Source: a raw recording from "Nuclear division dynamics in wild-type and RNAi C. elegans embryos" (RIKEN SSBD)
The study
A collection of 3D time-lapse recordings of early C. elegans embryos, either wild type or with one gene silenced by RNAi, made to measure nuclear division dynamics.

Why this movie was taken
It is one of the wild-type (N2) recordings, with no gene silenced. It was not selected for what it shows and may be uneventful. Imaging is label-free DIC, so there is no fluorescent marker and grey levels show optical relief, not the amount of any molecule. The six panels are six focal planes of the same embryo, 3.5 µm apart, in reading order (top row left to right, then bottom row); a nucleus can pass from one panel to the next. Scale 0.158 µm per pixel. There are 180 frames, 40 s apart, from 0 to 119.3 min of recording; time since fertilisation is not recorded. Anterior is not marked. Each frame was shrunk and divided by its median brightness, so overall brightness changes over time cannot be interpreted. 21 frames are missing from this copy and appear black; these are gaps in the file, not events in the embryo. Six planes sample depth coarsely.

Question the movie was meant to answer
When and where do nuclei divide in this unperturbed early embryo, and how do their number, position and timing change during the recording?

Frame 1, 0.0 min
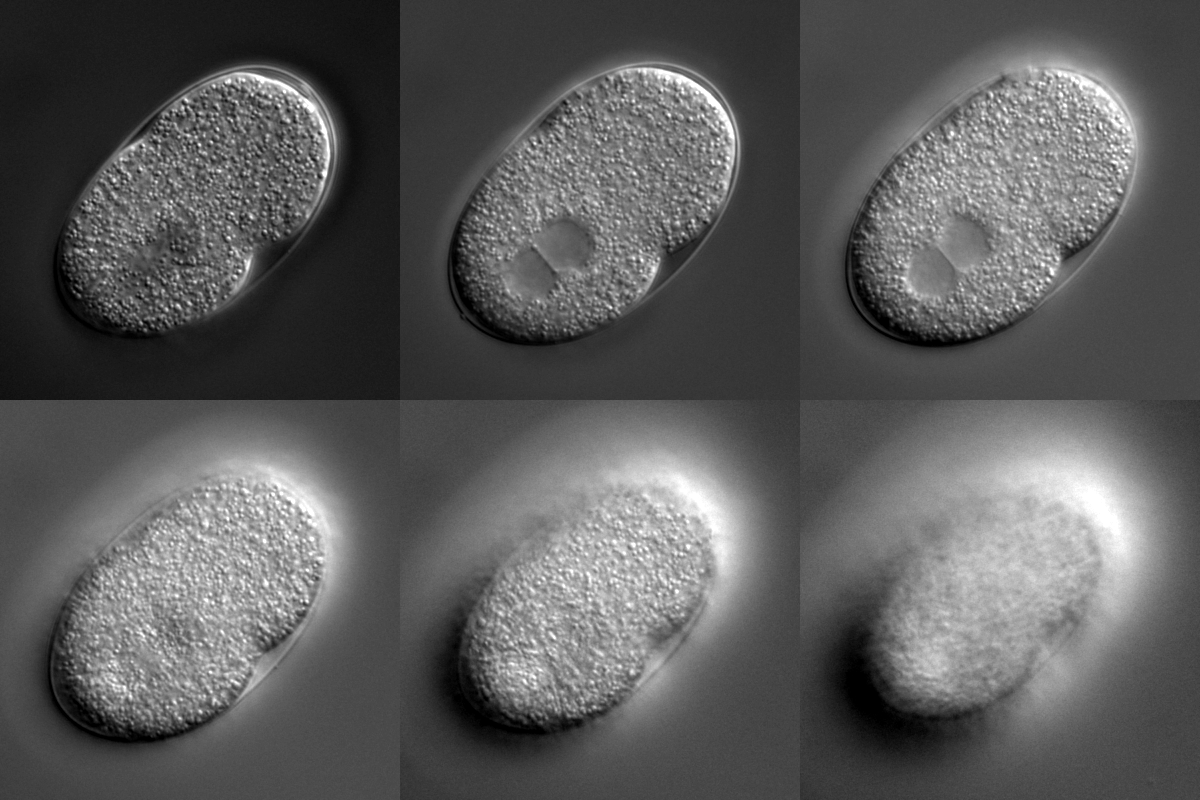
This is a fertilised *C. elegans* egg, still a single cell inside its eggshell, in the minutes before its first division. Its cytoplasm is packed with yolk and lipid granules that give DIC its rough relief, while nuclei exclude the granules and appear as smooth discs. Two such discs lie pressed together in the middle focal planes: the oocyte and sperm pronuclei have met, but a straight boundary still separates them, so both envelopes appear intact.

In this species the sperm normally marks the posterior, and the oocyte pronucleus travels toward it along microtubules from the sperm's centrosomes. The pair sits well off-centre, so the nearer end is probably posterior and the outer pronucleus paternal. The cortex is indented part-way along, most deeply on one flank, with no membrane crossing the cell. This is probably the pseudocleavage furrow, a transient product of the actomyosin contraction that accompanies PAR polarisation, and it should relax.

From other work, the joined pronuclei next move to the centre and rotate, their envelopes break down, and a posteriorly displaced spindle divides the zygote into a larger AB and a smaller P1. With no gene silenced, the recording tests the normal timing and placement of this and later divisions.

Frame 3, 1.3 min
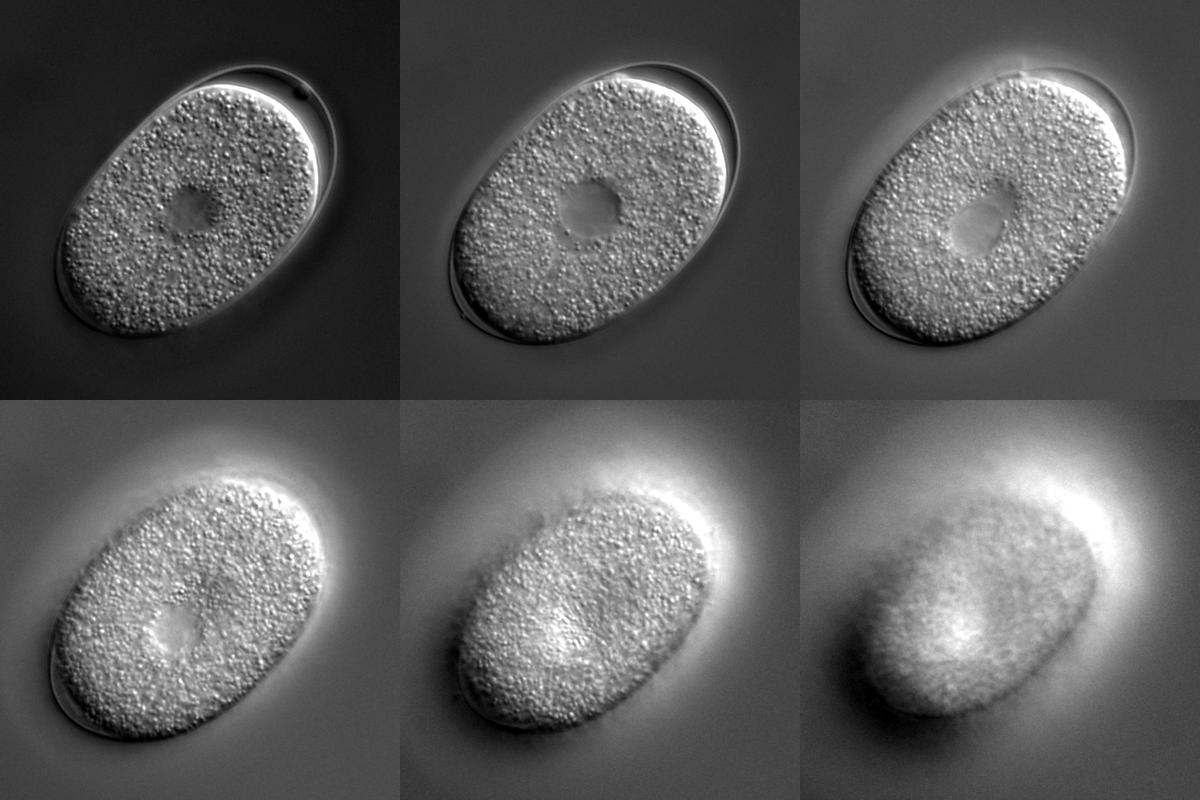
The joined pronuclei have moved to the cell centre and rotated, placing the future spindle where it will form. The pair has shifted about 8 µm from the presumed posterior. The pronuclei, which lay end to end along the long axis, are now stacked obliquely through depth: one smooth disc in the shallow planes, the other about 3 µm more posterior in the next planes. Their rims remain distinct, so the envelopes are probably still largely intact.

In other work, dynein pulls on astral microtubules to drive centration and rotation. Here, turning the pair across the egg should bring its two centrosomes close to the anterior-posterior axis; faint rows of granules on the posterior side may mark an aster.

The furrow has relaxed without cutting the cell, confirming pseudocleavage. As the cortex rounded up, a gap opened under the eggshell at the far end, where a small dark body, possibly a polar body, supports that end as anterior.

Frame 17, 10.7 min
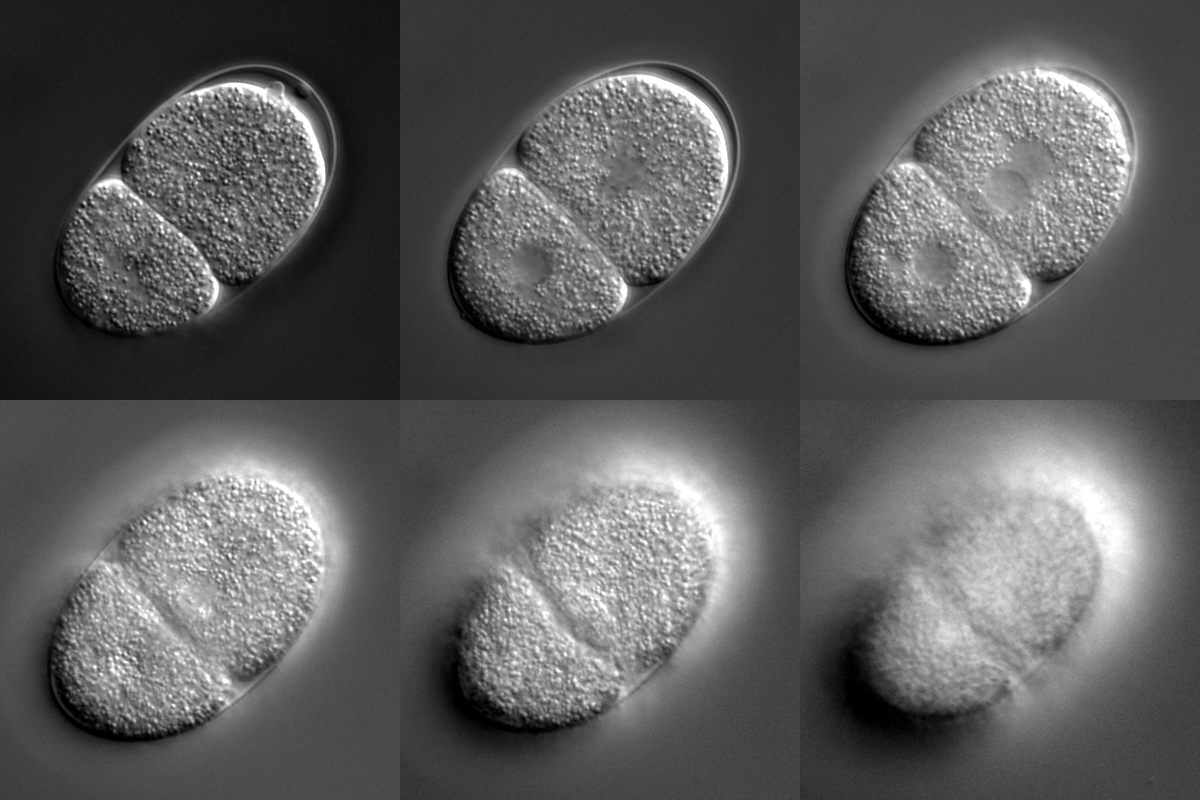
The zygote has completed its first, unequal division, producing a larger AB cell and a smaller P1 cell. The smooth pronuclei persist at 2.7 min but are gone by 4.7 min, as expected when the envelopes break down and the chromosomes join one spindle. At 6.0 min two granule-poor zones lie apart along the long axis, probably separated spindle poles in anaphase. Furrows enter from opposite flanks by 7.3 min, and a boundary crosses the cell by 9.3 min.

That boundary sits about 43% of the egg's length from the posterior, and the larger cell lies at the presumed anterior, confirming the axis. In other work, PAR-dependent cortical GPR-1/2, LIN-5 and dynein pull harder posteriorly, displacing the spindle, and RhoA-driven actomyosin closes the furrow between its poles.

Each daughter now has a smooth nucleus, so envelopes have re-formed. The second clear area anterior to AB's nucleus is probably its centrosomal region, not another nucleus.

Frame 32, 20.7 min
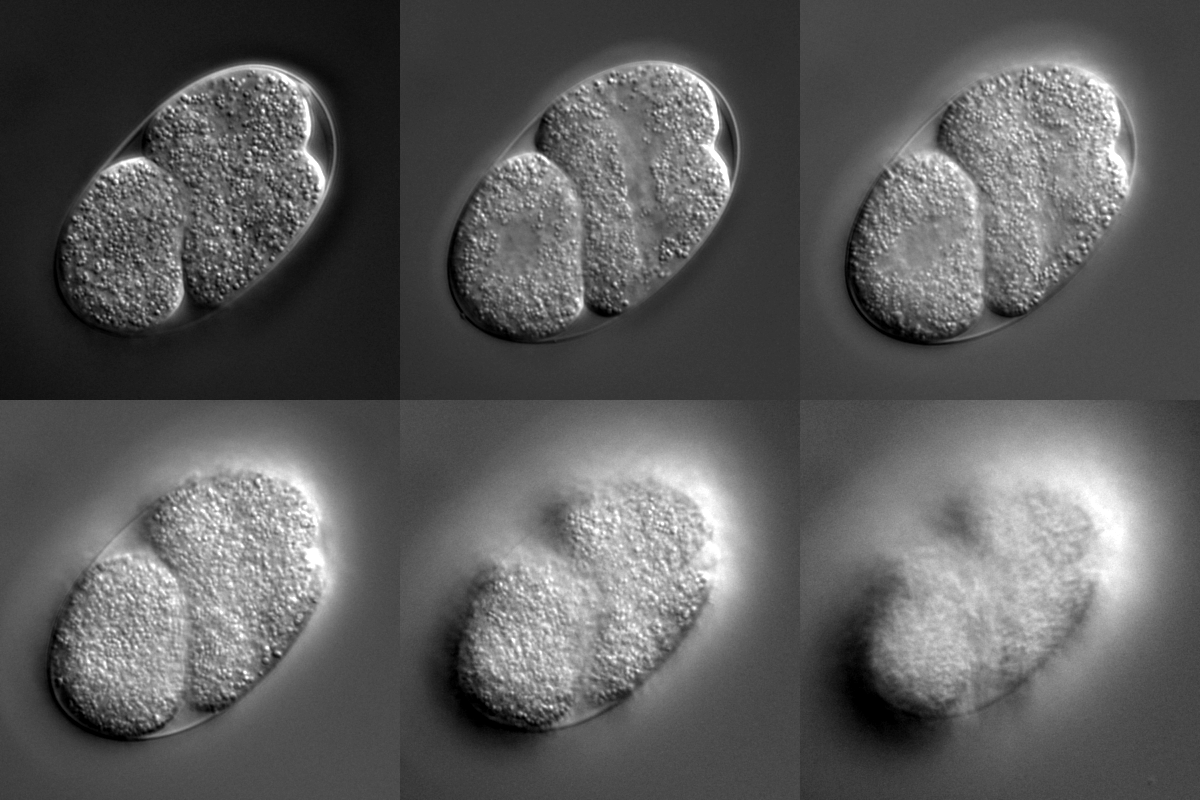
AB is dividing ahead of P1, so the two cell cycles have become asynchronous. Both nuclei swell through 14.0 min as AB's moves to its cell centre; only one disc remains there, supporting the reading of the second clear area as centrosomal. By 18.7 min AB has rounded up, bulging into P1, and its nucleus has lost its smooth outline, while P1's is still intact. By 20.7 min AB is elongated around a long granule-poor zone, probably its anaphase spindle, and a furrow cuts in from its anterior side without yet crossing the cell. P1's nucleus has now become a diffuse clear area, so its envelope has probably broken down.

In other work, AB's larger size and higher PLK-1 and CDC-25 advance its mitosis, while checkpoint activity delays P1.

AB's division axis lies oblique to the egg axis, and the AB-P1 boundary has tilted with it. In other work, AB's skew rate follows chiral, counter-rotating cortical flow rather than spindle elongation, with friction against the shell probably helping to turn the cell (PMC7394549); neither is visible here. The more posterior half would become ABp, tentatively marking that flank dorsal.

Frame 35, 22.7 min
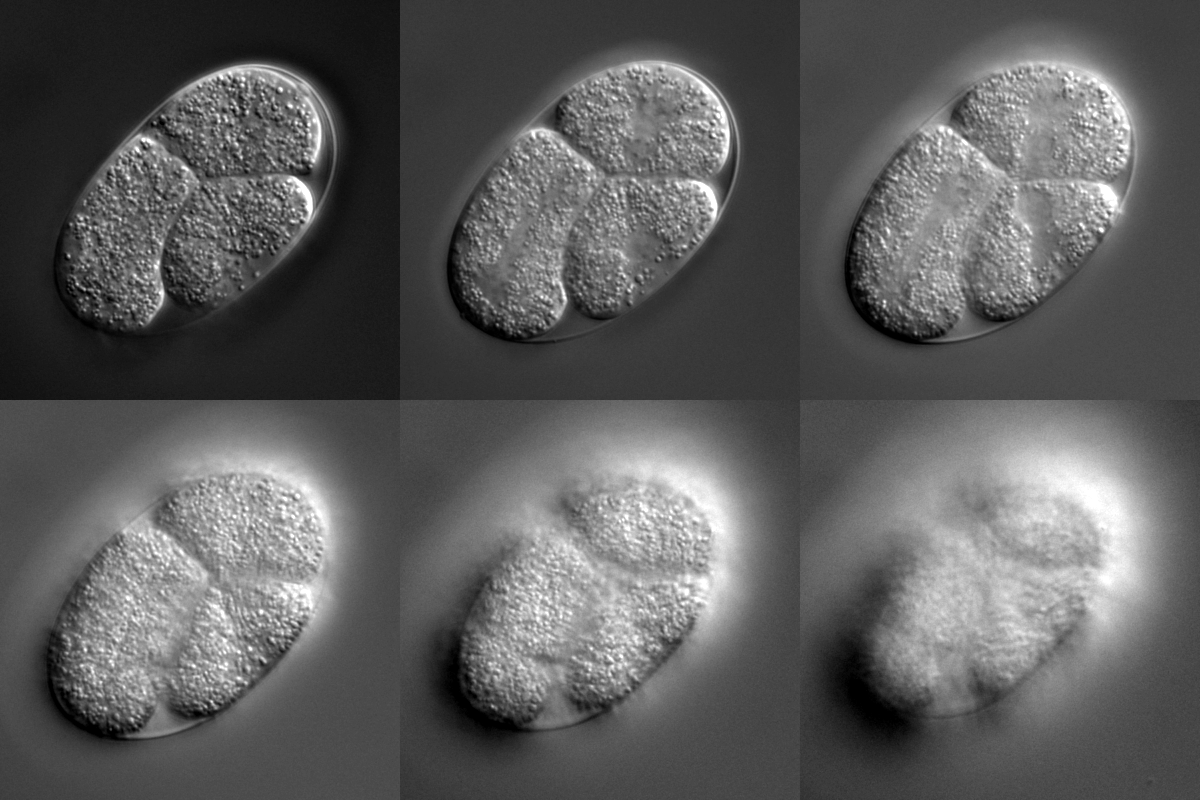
AB completes cytokinesis as P1 enters anaphase, so the embryo now has three cells. AB's furrow deepens from its anterior side at 21.3 min. By 22.0 min a boundary spans the shallowest plane, and by 22.7 min it crosses the middle planes too. Each AB daughter holds a granule-poor area, but neither shows a crisp nuclear disc, so nuclear envelopes are probably still re-forming.

P1's clear area stretches from 22.0 min into a long, narrow zone along the egg axis, probably its anaphase spindle, trailing AB by roughly two minutes. In other work, P1's centrosomes rotate onto this axis to divide PAR-polarised cytoplasm into EMS and P2. A notch near P1's posterior end in deeper planes may be an early furrow.

P1 also elongates forward along the flank opposite the more posterior AB daughter. Crowding within the eggshell probably guides this, supporting that daughter as dorsal ABp and placing future EMS ventrally.

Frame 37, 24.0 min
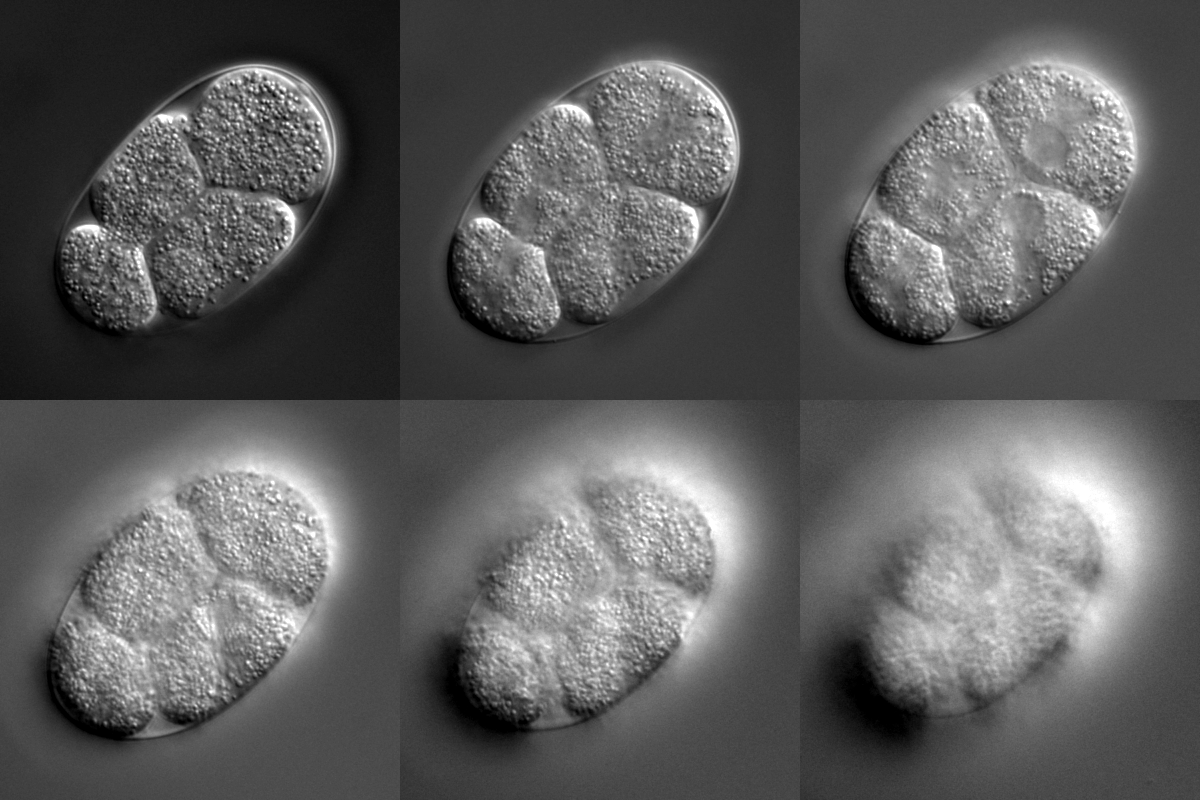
P1 completes its unequal division, giving the four-cell embryo: ABa anterior, ABp dorsal, EMS ventral and a smaller P2 at the posterior. At 23.3 min a boundary already crosses P1 in the middle and deeper planes, while the shallowest plane is still uncut; by 24.0 min it crosses there too. The furrow therefore closed from one side of the cell, supporting the earlier posterior notch as its start. P1 finishes cytokinesis about 1.5-2 min after AB, preserving the lag.

ABa's nuclear envelope has re-formed, shown by a small smooth disc in the third plane. ABp has a less sharply bounded clear area, probably its nucleus, but EMS and P2 show only diffuse granule-poor zones, fitting their later mitotic exit.

The cells now form a diamond, with P2 touching EMS and ABp but apparently not ABa. In other work, these contacts let P2 send Notch signals to ABp and Wnt signals to EMS, giving the sister AB cells different fates and polarising EMS.

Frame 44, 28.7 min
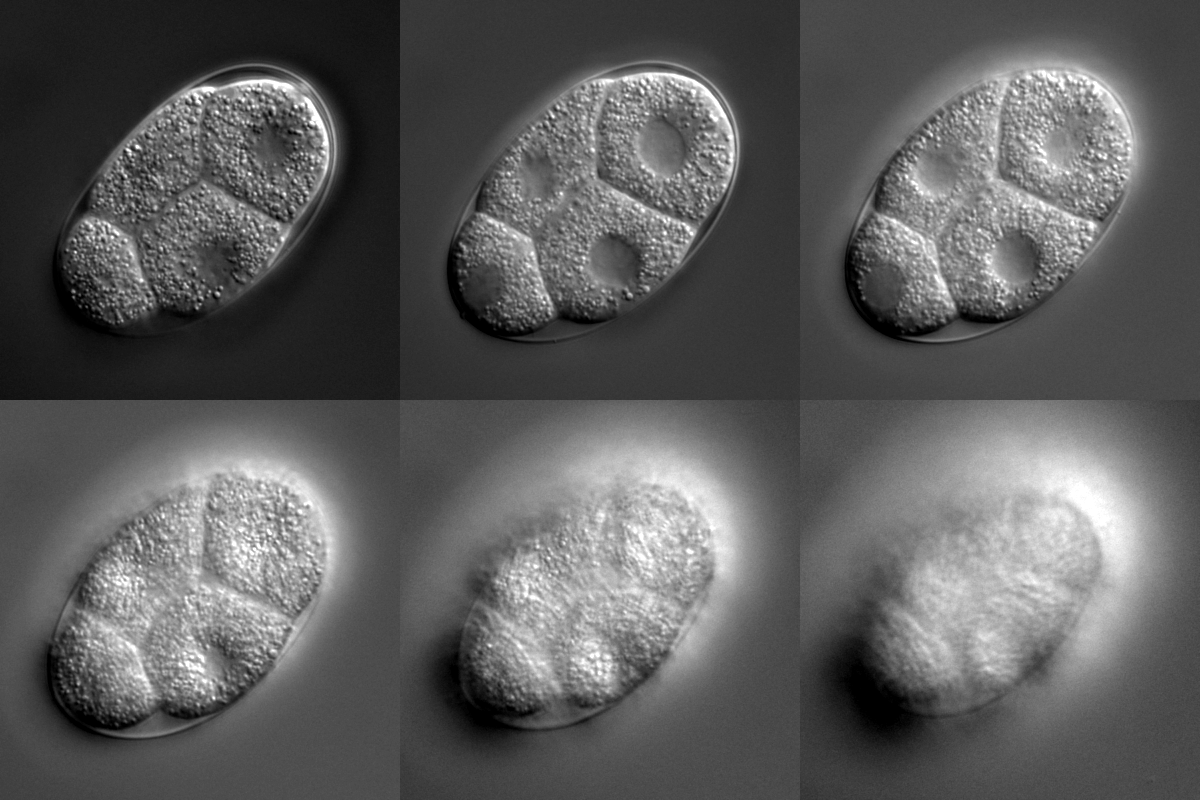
All four cells have entered interphase, rebuilding and enlarging their nuclei for the next DNA replication. ABa's small disc grows to roughly 7 µm across and is now sharpest one plane shallower. EMS and P2 resolve from diffuse clear zones into distinct nuclei by about 26.7 min, and ABp's clear area is confirmed as a nucleus spanning two planes. This growth probably reflects nuclear import and chromatin decondensation; DIC cannot show replication itself.

P2's clear zone began near its anterior neighbours, but its nucleus now lies nearer the outer, posterior side. Centrosomal microtubules probably pulled it there.

The cells also settle together. Rounded outlines and deep clefts give way to flatter, broader contacts, especially where ABa meets ABp and EMS. As mitotic cortical tension falls, adhesion (in other work, E-cadherin/HMR-1) can spread these contacts. The diamond arrangement persists, keeping P2 against both ABp and EMS for the signalling expected at this stage.

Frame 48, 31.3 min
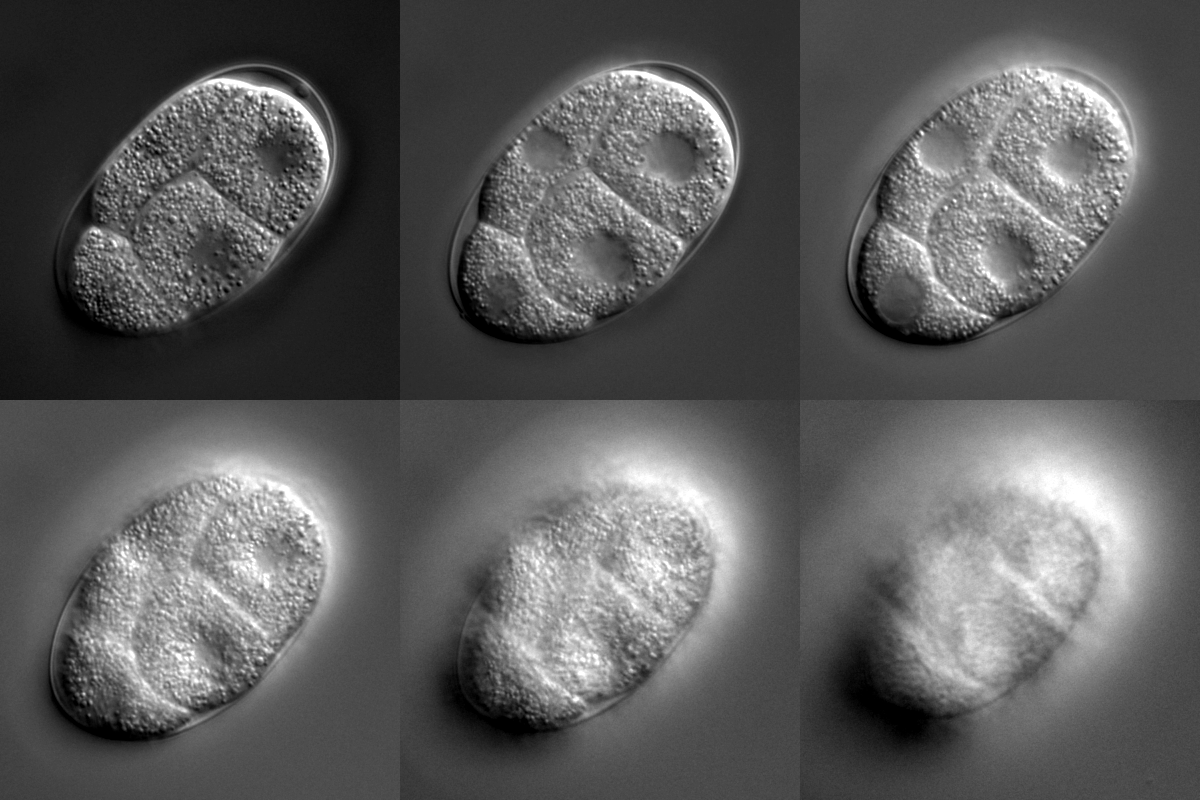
All four cells are still in interphase or early prophase, each with an intact nucleus, while they slide against one another inside the eggshell. P2 spreads dorsally around ABp: the dorsal cleft between them has nearly closed by 30.0 min, and their boundary becomes longer and more curved as ABp bulges into P2. On the opposite, ventral flank, a gap opens under the shell where P2 meets EMS. The ventral end of the ABa-EMS boundary shifts anteriorly, while ABa's contact with ABp extends further posteriorly along the dorsal side.

Adhesion and differences in actomyosin tension probably drive this repacking, with the rigid shell redirecting each movement; a slight roll of the embryo could contribute. P2 keeps contact with both ABp and EMS, so Notch and Wnt signalling remain geometrically possible, though DIC cannot show it.

EMS's nucleus has become larger and more clearly bounded, and P2's is sharper in the third plane. Neither AB daughter shows envelope breakdown or a spindle, so the next division has not visibly begun.

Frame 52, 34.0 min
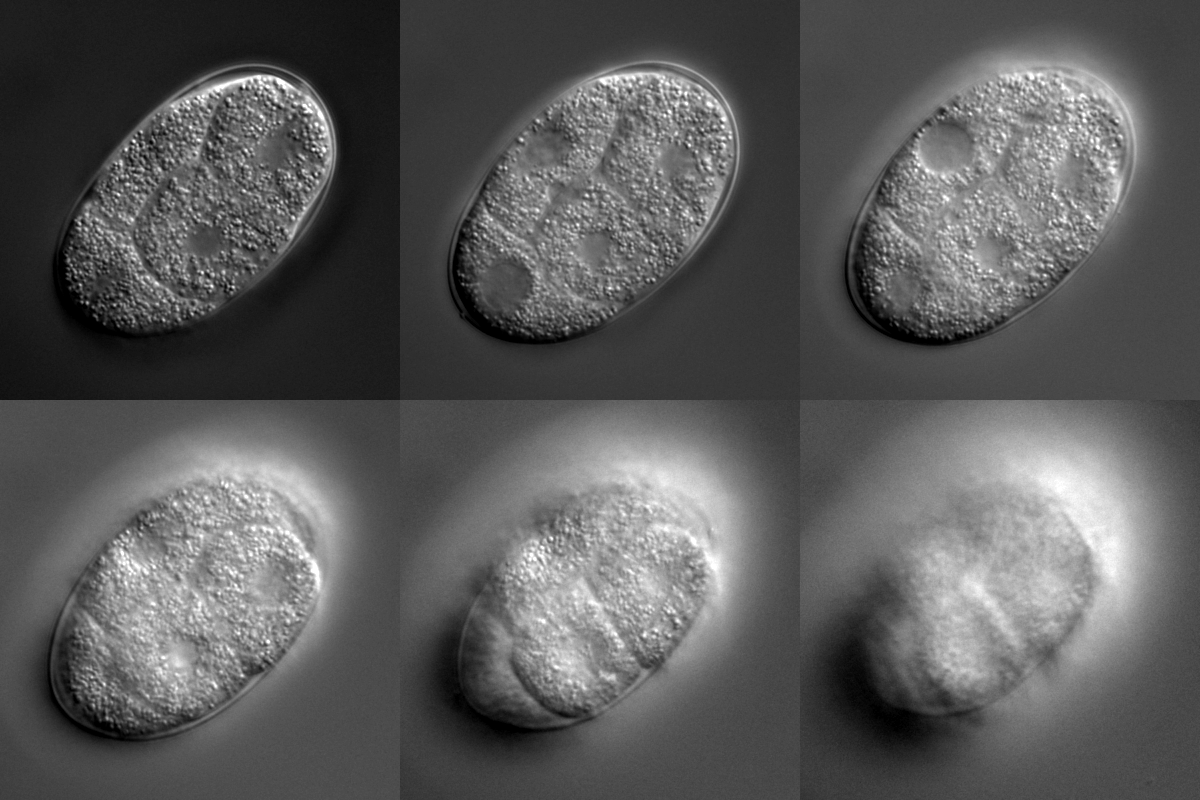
ABa and ABp have entered mitosis together and are elongating through depth, while EMS and P2 still keep large, smooth nuclei. The AB daughters' nuclei become ragged at 32.0 min and shrink to small, ill-defined clear zones by 33.3 min, as expected when their envelopes break down. By 34.0 min each AB daughter holds granule-poor zones stacked from the shallow to the fourth plane, probably an anaphase spindle lying across the egg, and rounded deep halves of ABa and ABp come into view in the fourth and fifth planes. In other work, the two AB daughters divide synchronously along the left-right axis, ahead of EMS and P2.

Their neighbours shift abruptly between 33.3 and 34.0 min. P2's nucleus becomes sharpest one plane shallower, EMS's stays crisp in the third plane but fades in the second, and the gap beneath the shell at ABa's end shrinks in the shallow planes while a cleft appears deeper there. The elongating AB daughters probably push against the other cells inside the tight shell; a partial roll about the long axis could add to this. P2 and EMS also flatten together, reducing the cleft between them on the ventral flank.

